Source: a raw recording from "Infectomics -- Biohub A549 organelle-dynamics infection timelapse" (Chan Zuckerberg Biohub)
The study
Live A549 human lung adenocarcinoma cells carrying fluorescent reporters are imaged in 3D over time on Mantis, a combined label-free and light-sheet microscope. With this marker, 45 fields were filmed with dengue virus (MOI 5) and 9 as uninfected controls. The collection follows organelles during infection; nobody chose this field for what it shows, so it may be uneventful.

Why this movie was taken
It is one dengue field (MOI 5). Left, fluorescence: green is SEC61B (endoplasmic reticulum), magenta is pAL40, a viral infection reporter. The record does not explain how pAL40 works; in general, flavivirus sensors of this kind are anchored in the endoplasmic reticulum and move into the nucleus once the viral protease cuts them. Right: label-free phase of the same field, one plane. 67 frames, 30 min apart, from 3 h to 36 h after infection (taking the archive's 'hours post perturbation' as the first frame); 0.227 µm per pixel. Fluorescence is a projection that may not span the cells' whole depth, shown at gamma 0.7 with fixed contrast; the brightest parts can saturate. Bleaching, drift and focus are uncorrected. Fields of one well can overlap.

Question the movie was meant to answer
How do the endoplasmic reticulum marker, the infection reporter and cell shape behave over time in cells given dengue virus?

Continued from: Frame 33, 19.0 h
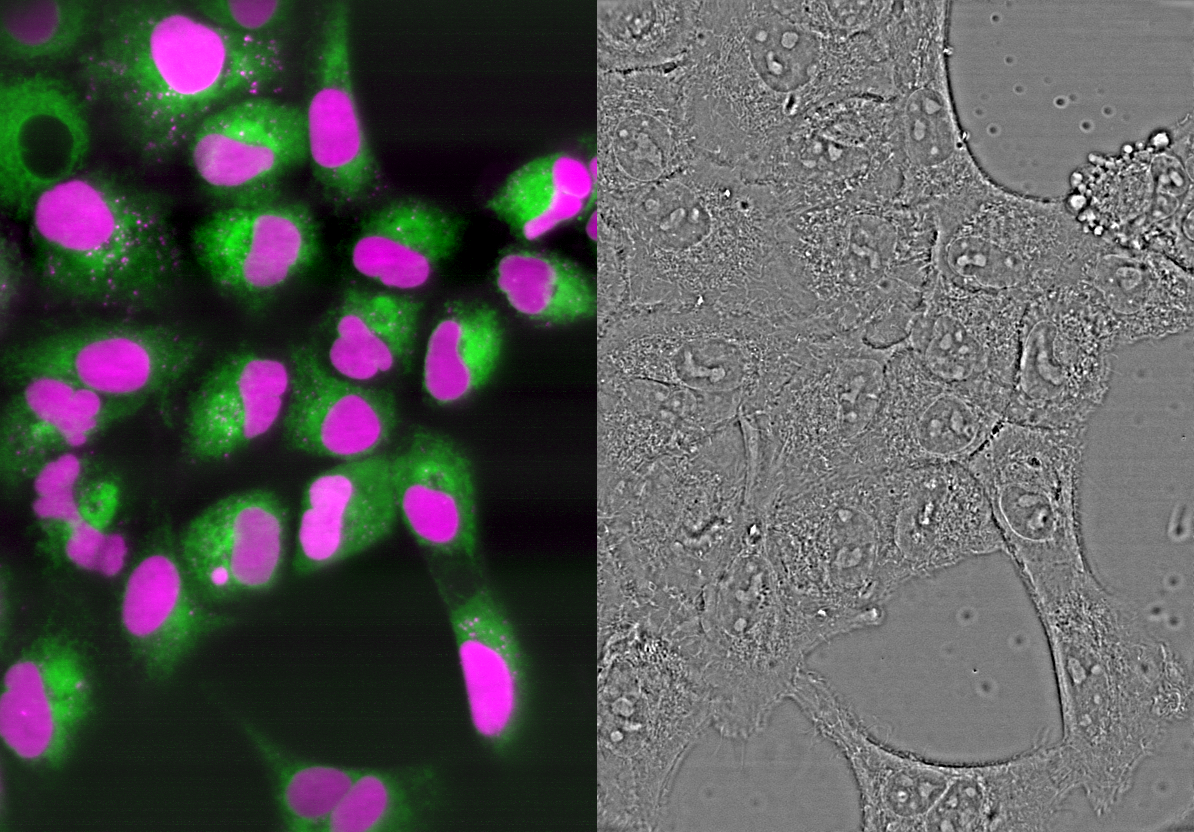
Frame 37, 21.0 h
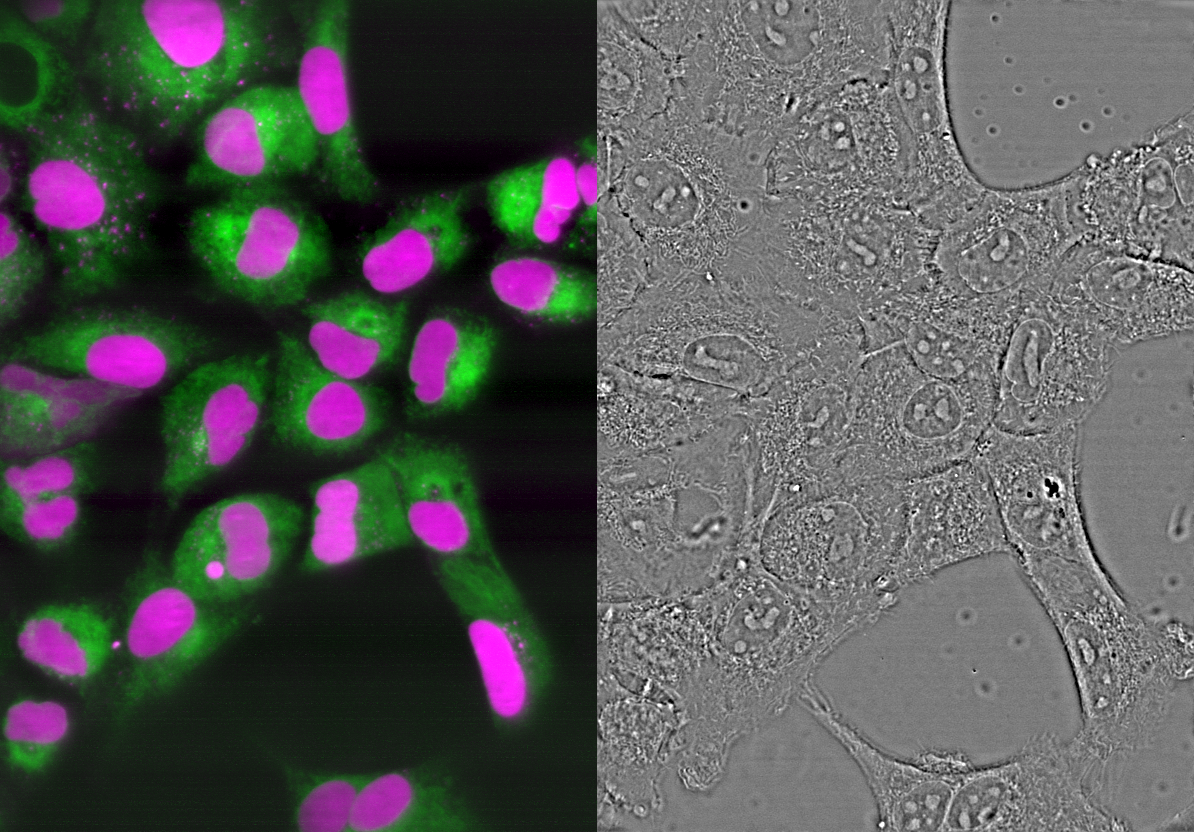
Infected-looking cells are still dividing while their ER and nuclei deform. The lower-left corner cell releases nuclear pAL40 into its cytoplasm by 20 h while still spread, rounds with retraction fibres at 20.5 h, and is two daughters with refilled nuclei by 21 h. The left-edge neighbour, one of the sisters born at 15–15.5 h, had an increasingly branched nucleus and suddenly loses pAL40 to the cytoplasm at 21 h. This could be mitotic entry, since the corner cell also leaked before rounding, or rupture of a strained nuclear envelope; rounding or refilling would help decide.

The juxtanuclear ER compartment is not simply growing. In the multilobed cell, the SEC61B ring fades by about 20 h and the nucleus folds into two facing lobes, whereas the central cell keeps its ring. Nuclear deformation can therefore outlast the ring, perhaps through cytoskeletal tension. The right-edge cell is losing its blebs, with only some edge beads left at 21 h, while retaining nuclear pAL40. The cell was already beaded at 17 h, before it rounded, so blebbing is a poor sign of early death, although its nucleus remains constricted.

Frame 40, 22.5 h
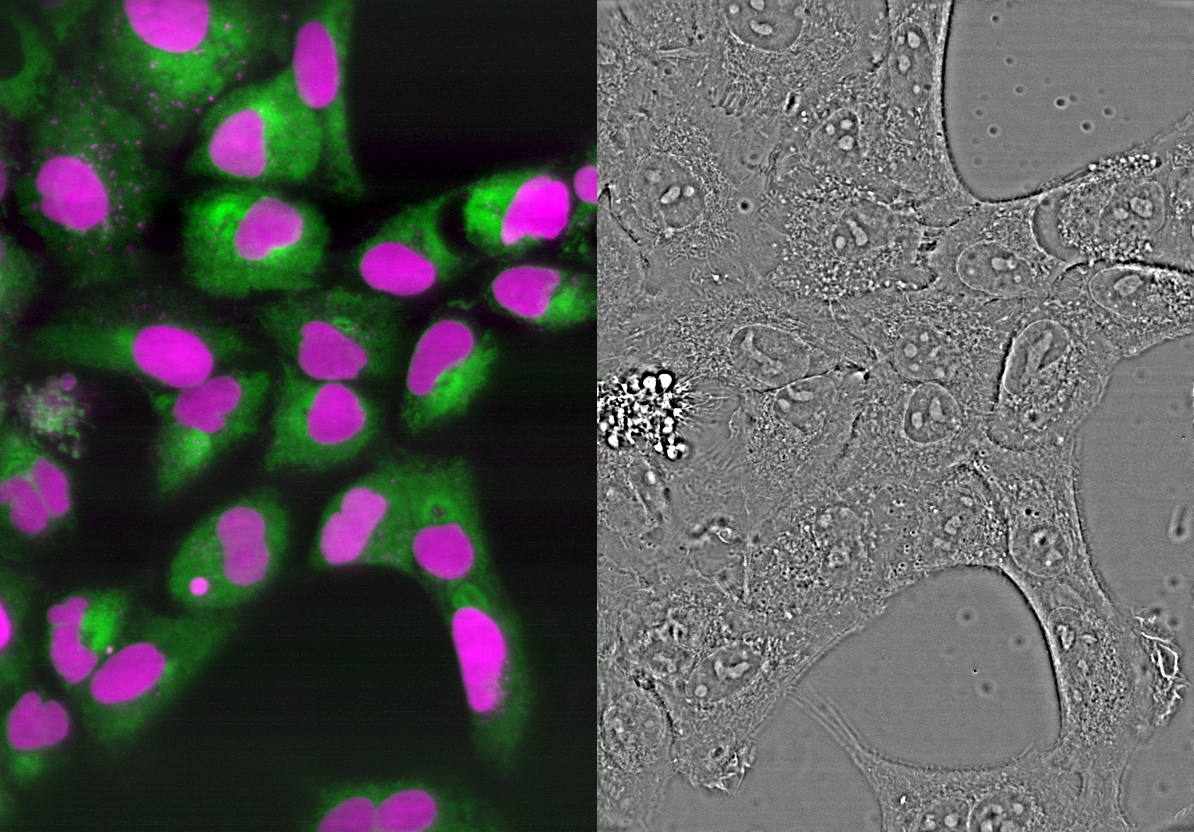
The left-edge neighbour has died, giving this field its first clear death, and its last hour points to a nuclear rupture that first resealed. At 21 h its pAL40 filled the cytoplasm. By 21.5 h the still-flat cell had drawn most of the reporter back into its branched nucleus, dimmer than before and with a small detached pAL40 body beside it. By 22 h it had collapsed into a cluster of highly refractile blebs with broken SEC61B clumps, and it is still like that at 22.5 h, with no daughters. It never rounded, so mitosis is unlikely. A strained, branched nucleus probably tore, was sealed again and resumed import; irreversible caspase attack on the envelope fits this recovery less well. Whether the rupture triggered the death is a guess. The fragmentation resembles apoptosis, but there is no caspase marker to confirm it.

Nuclear deformation alone does not predict death. The right-edge cell's constricted nucleus has become a fuller oval by 22.5 h. The central cell's SEC61B ring shrinks while its nucleus rounds, whereas a daughter of the corner cell, born at about 21 h, already has a lobed nucleus around a dense ER patch, again soon after mitosis.

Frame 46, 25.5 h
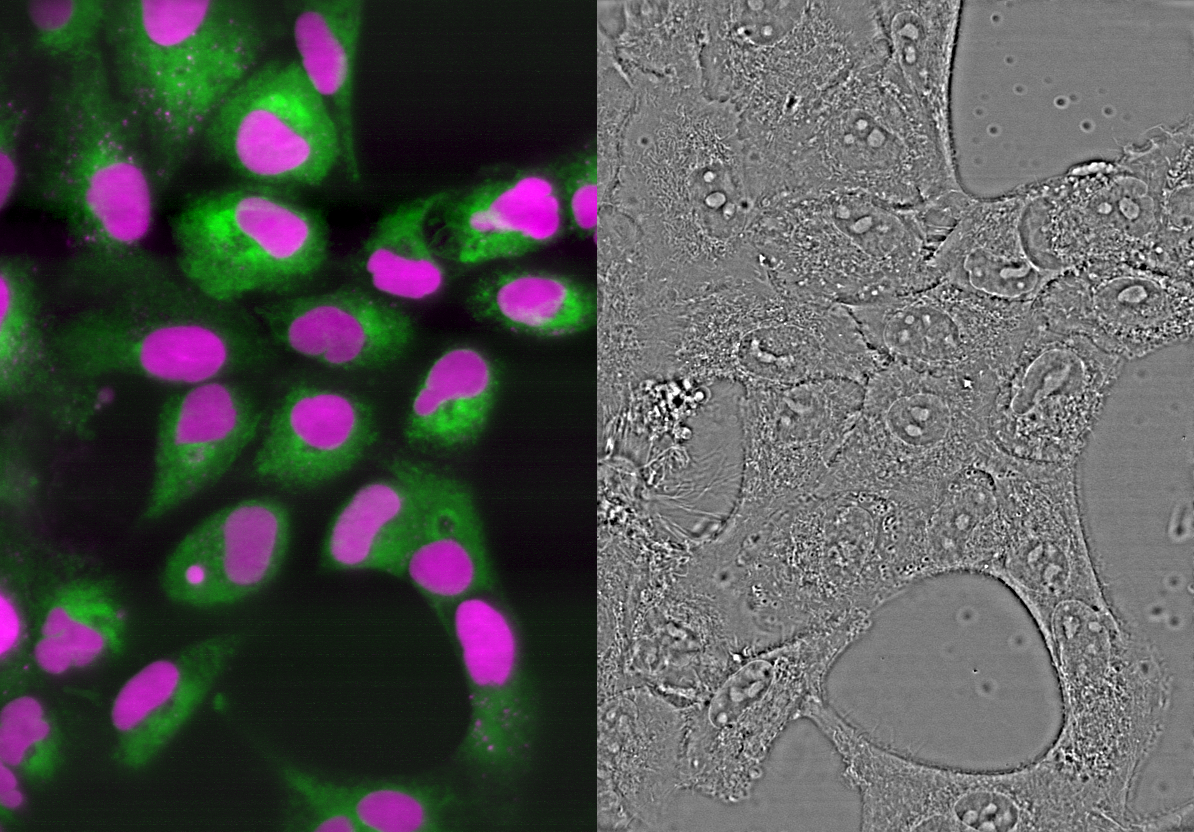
A second cell has probably died, and it is the sister of the first: both were born at 15–15.5 h and folded their nuclei soon afterwards. Its two facing lobes still hold pAL40 at 23 h, the cell draws toward the field edge by 24 h, and by 24.5 h it is a refractile cluster of SEC61B-bearing blebs. The two deaths are therefore not independent. A shared history, such as an early or heavy infection in the mother or a damaged mitosis, could explain both the folding and the deaths, and other indented nuclei persist. Here the cell leaves view too soon to tell whether pAL40 escaped beforehand. The first corpse loses most of its pAL40 by 23.5 h and later its SEC61B, consistent with a leaky membrane, and a gap opens beside it.

Survivors keep nuclear pAL40 and continue remodelling. Beside the gap, one cell's nucleus caps a dim-centred SEC61B patch at 24–25 h, then lengthens as the patch shrinks. The compact right-hand nucleus becomes lobed against dense ER. No cell clearly divides in this interval, but that is too short to show cell-cycle arrest.

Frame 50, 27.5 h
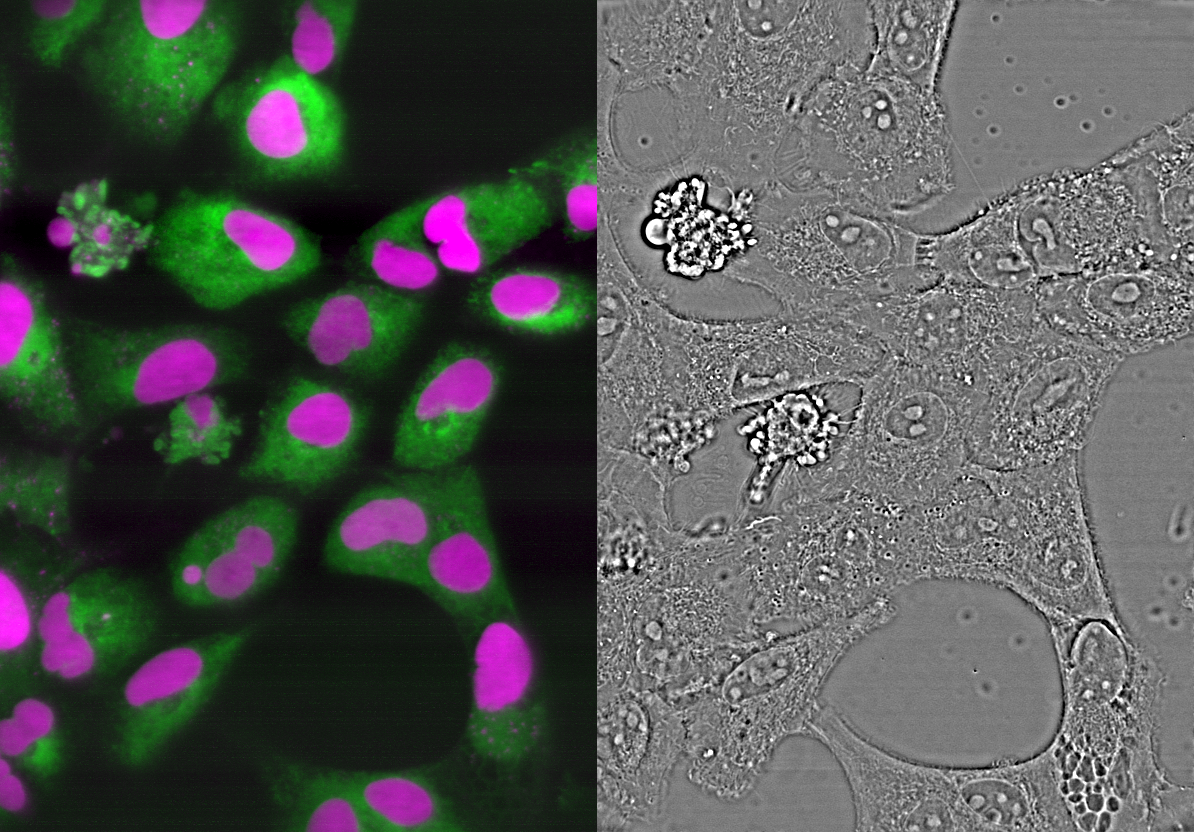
Death is spreading to cells whose nuclei are not severely folded. The large punctate cell at upper left still has a smooth, pAL40-filled nucleus at 26 h. By 26.5 h it is a refractile cluster of SEC61B-bearing blebs, and by 27 h its pAL40 has broken into small bodies. The cell beside the gap, a daughter of the triangular cell whose nucleus had capped the SEC61B patch, is spread at 27 h and collapses by 27.5 h. Neither leaks pAL40 visibly beforehand, unlike the first cell to die, so any nuclear barrier failure came within about 30 minutes of collapse. This again resembles apoptosis, though cell death type is unmarked. Uninfected fields show no comparable collapse by this time.

The lower-right cell instead develops large vacuoles from about 26 h while keeping its nuclear pAL40. SEC61B does not clearly line them, so swollen endosomes or dilated ER both remain possible. Other survivors keep remodelling: the upper-right nucleus narrows into a dense hourglass, and the nucleus with a satellite pAL40 body becomes lobed.

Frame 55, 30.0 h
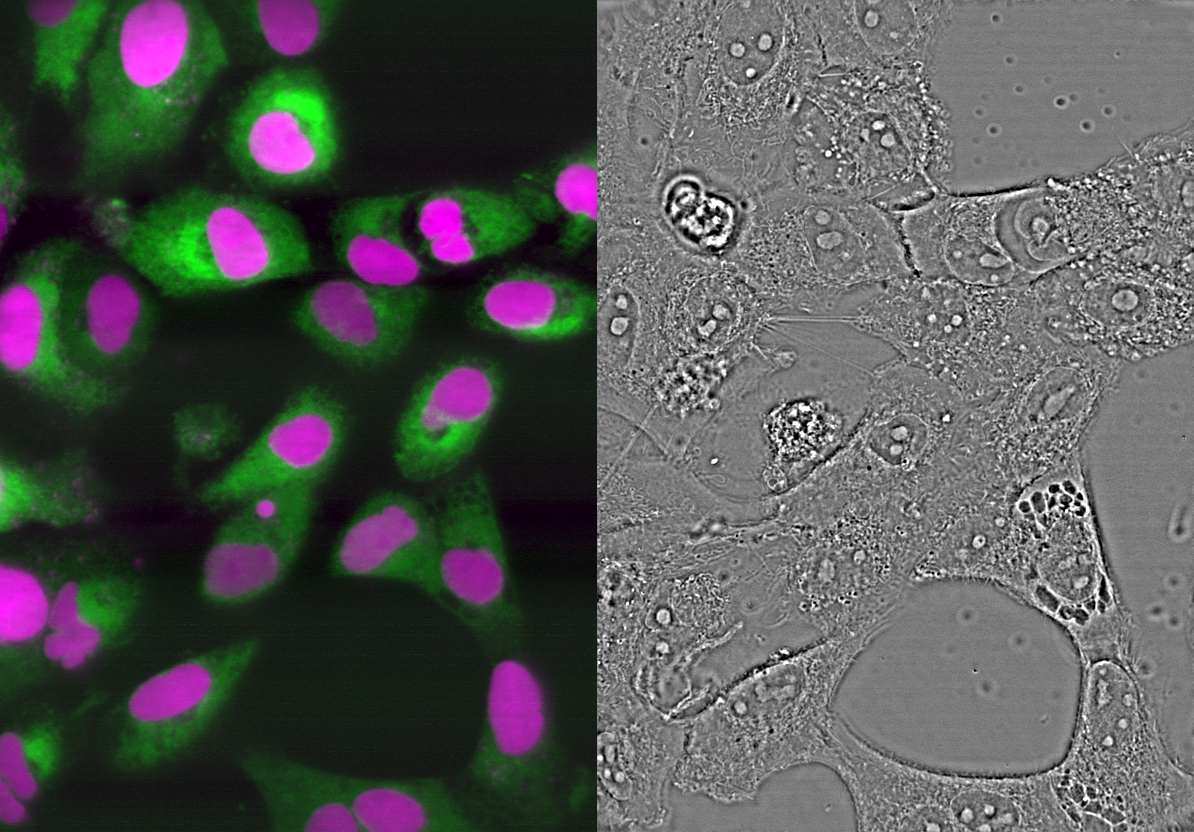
Infected-looking cells are forming large vacuoles, and these can subside without immediately killing the cell. The lower-right cell's vacuoles shrink from about 29 h while its nucleus keeps pAL40. The hourglass-nucleus cell has a smaller episode near 28.5–29 h, and the right-hand cell of the pair above the cell-free opening abruptly vacuolates by 30 h. SEC61B is excluded from the vacuole interiors but leaves faint strands between them. Those could be ordinary ER squeezed between swollen endosomes or macropinosomes, or the membrane of dilated ER, and projection blur does not separate the two.

The two recent corpses are becoming leaky: the later one loses about 70% of its pAL40 between 28 and 28.5 h while most of its SEC61B remains, the earlier one fades more gradually, and SEC61B declines afterward. This resembles secondary necrosis after apoptosis. The neighbour above the later corpse retracts, leaving taut fibres, and no new death or division is clear.

Nuclear folding also remains reversible: the three-lobed nucleus rounds, while its pAL40-rich satellite moves away, probably a micronucleus with an intact envelope. Elsewhere, dense ER still fills nuclear notches.

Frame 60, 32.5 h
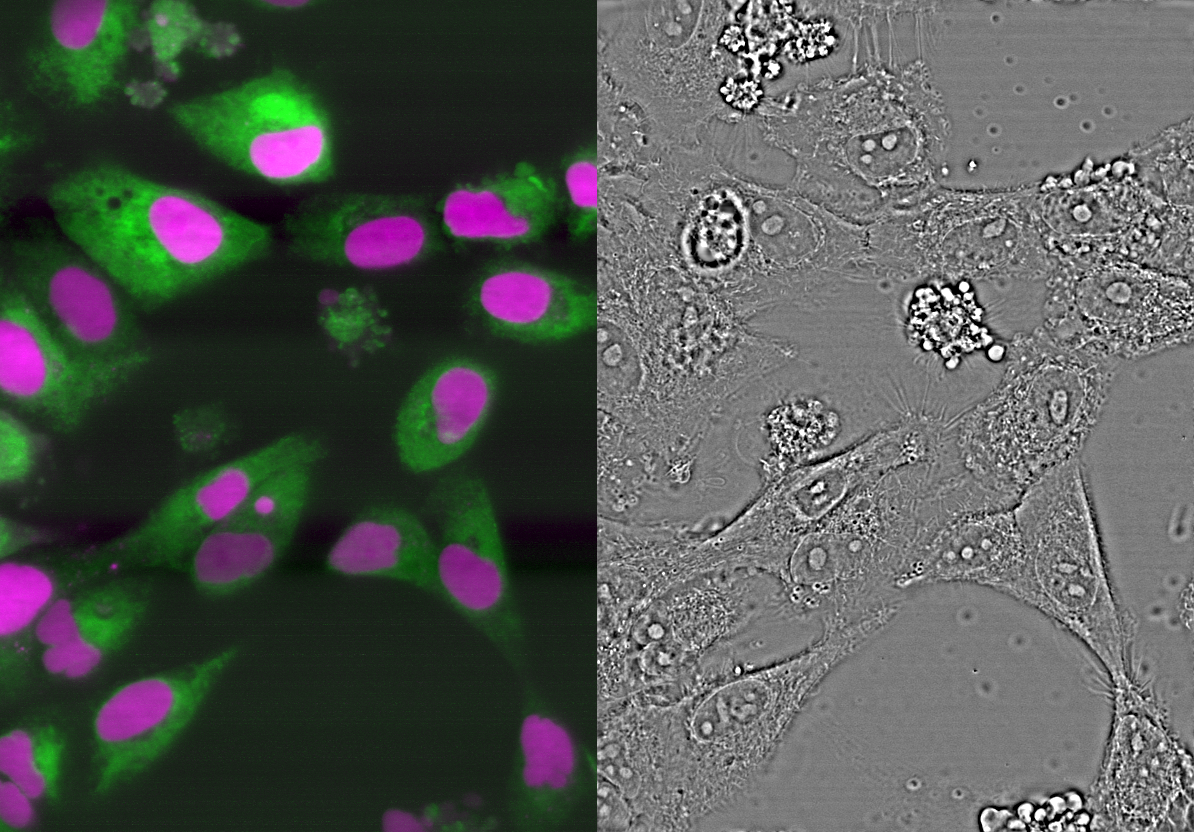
Death has accelerated: cells collapse at three sites within an hour. The large upper-left cell is spread with a smooth, pAL40-filled nucleus at 31.5 h and a SEC61B-bearing bleb cluster by 32 h. The notched-nucleus cell in the centre, the triangular cell's other daughter, and the bottom-edge cell, or adjoining pair, follow by 32.5 h. None visibly leaks pAL40 beforehand, and smooth and indented nuclei are both affected, so nuclear shape is a poor predictor. Uninfected fields show no such collapses over the same hours and their cells still divide, so the stress of imaging alone is unlikely to be the cause. After hours of high reporter signal, this fits accumulated infection stress triggering an abrupt, apoptosis-like program. The upper-left corpse already has little pAL40, suggesting rapid nuclear breakdown, unless rounding lifted material out of the projection. Losing the bottom cell opens the cell-free space further.

Vacuolation has not yet killed: the right-hand cell of the pair clears its vacuoles by 32 h, and a lower-left cell's episode subsides. The former hourglass-nucleus cell blebs at its edge but keeps nuclear pAL40. A left-edge cell shows cytoplasmic pAL40 from 31 h, contracts with blebs at its edge by 32 h and has gone from view by 32.5 h. Leakage before death is more likely than mitosis, but most of the cell lay outside the field.

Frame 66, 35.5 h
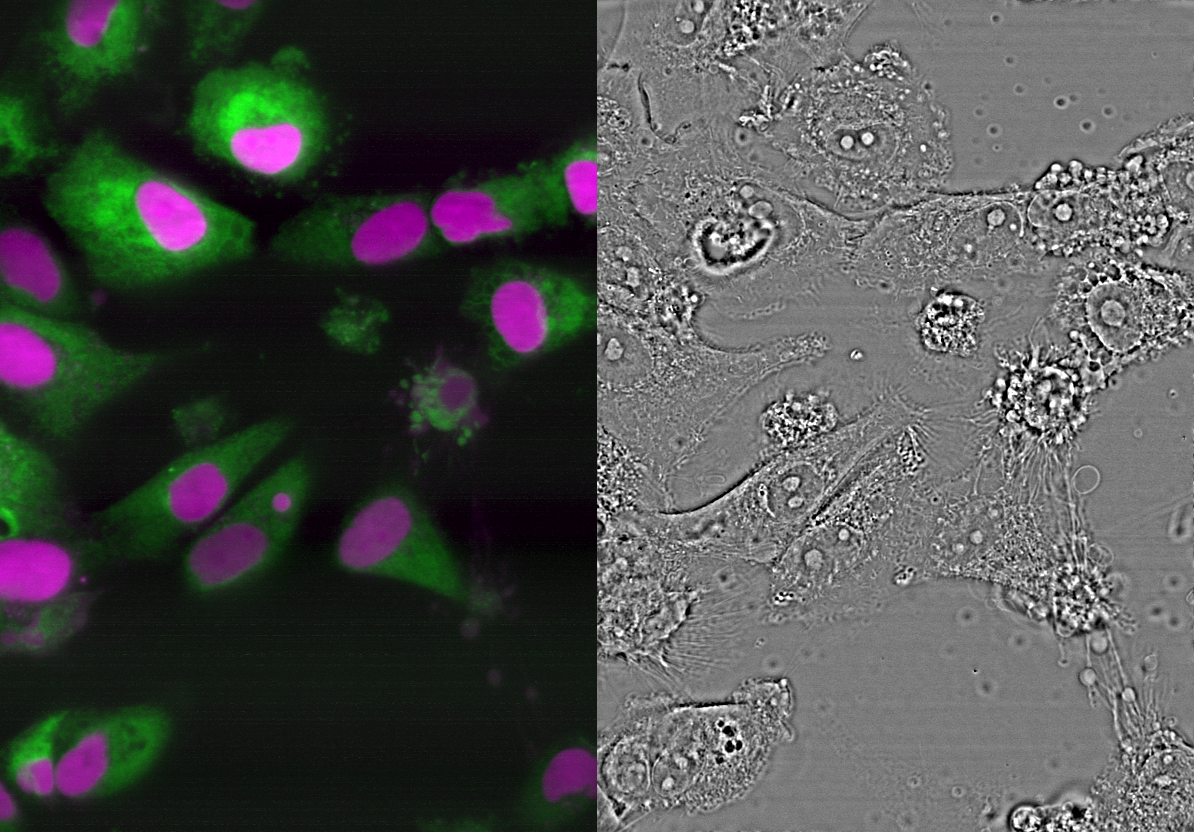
Death continues to take cells with high nuclear pAL40, and their nuclei now leak quickly afterward. The right-hand cell of the pair above the opening detaches and rounds by 33.5 h, and its pAL40 fades almost completely by 35 h. It had cleared its vacuoles by 32 h, so its recovery was temporary. The compact right-hand cell above it, its nucleus still notched, stays spread until 34 h; by 34.5 h it is a shrunken pAL40 body ringed by SEC61B-bearing blebs, then dims over the next hour. A lobed-nucleus cell near the left edge, a daughter of the corner cell that divided at 20.5–21 h, loses its nuclear signal between 35 and 35.5 h, probably another death.

Corpses lose pAL40 before SEC61B, as expected if soluble released reporter escapes while membrane-anchored translocon stays in ER fragments.

The right-hand cell below the beaded one vacuolates from about 33 h; SEC61B forms a mesh between vacuoles, leaving their origin unresolved. Survivors keep nuclear pAL40, and the upper SEC61B-rich cell retains its dense juxtanuclear ER while its edge draws in, scattering small SEC61B bodies.

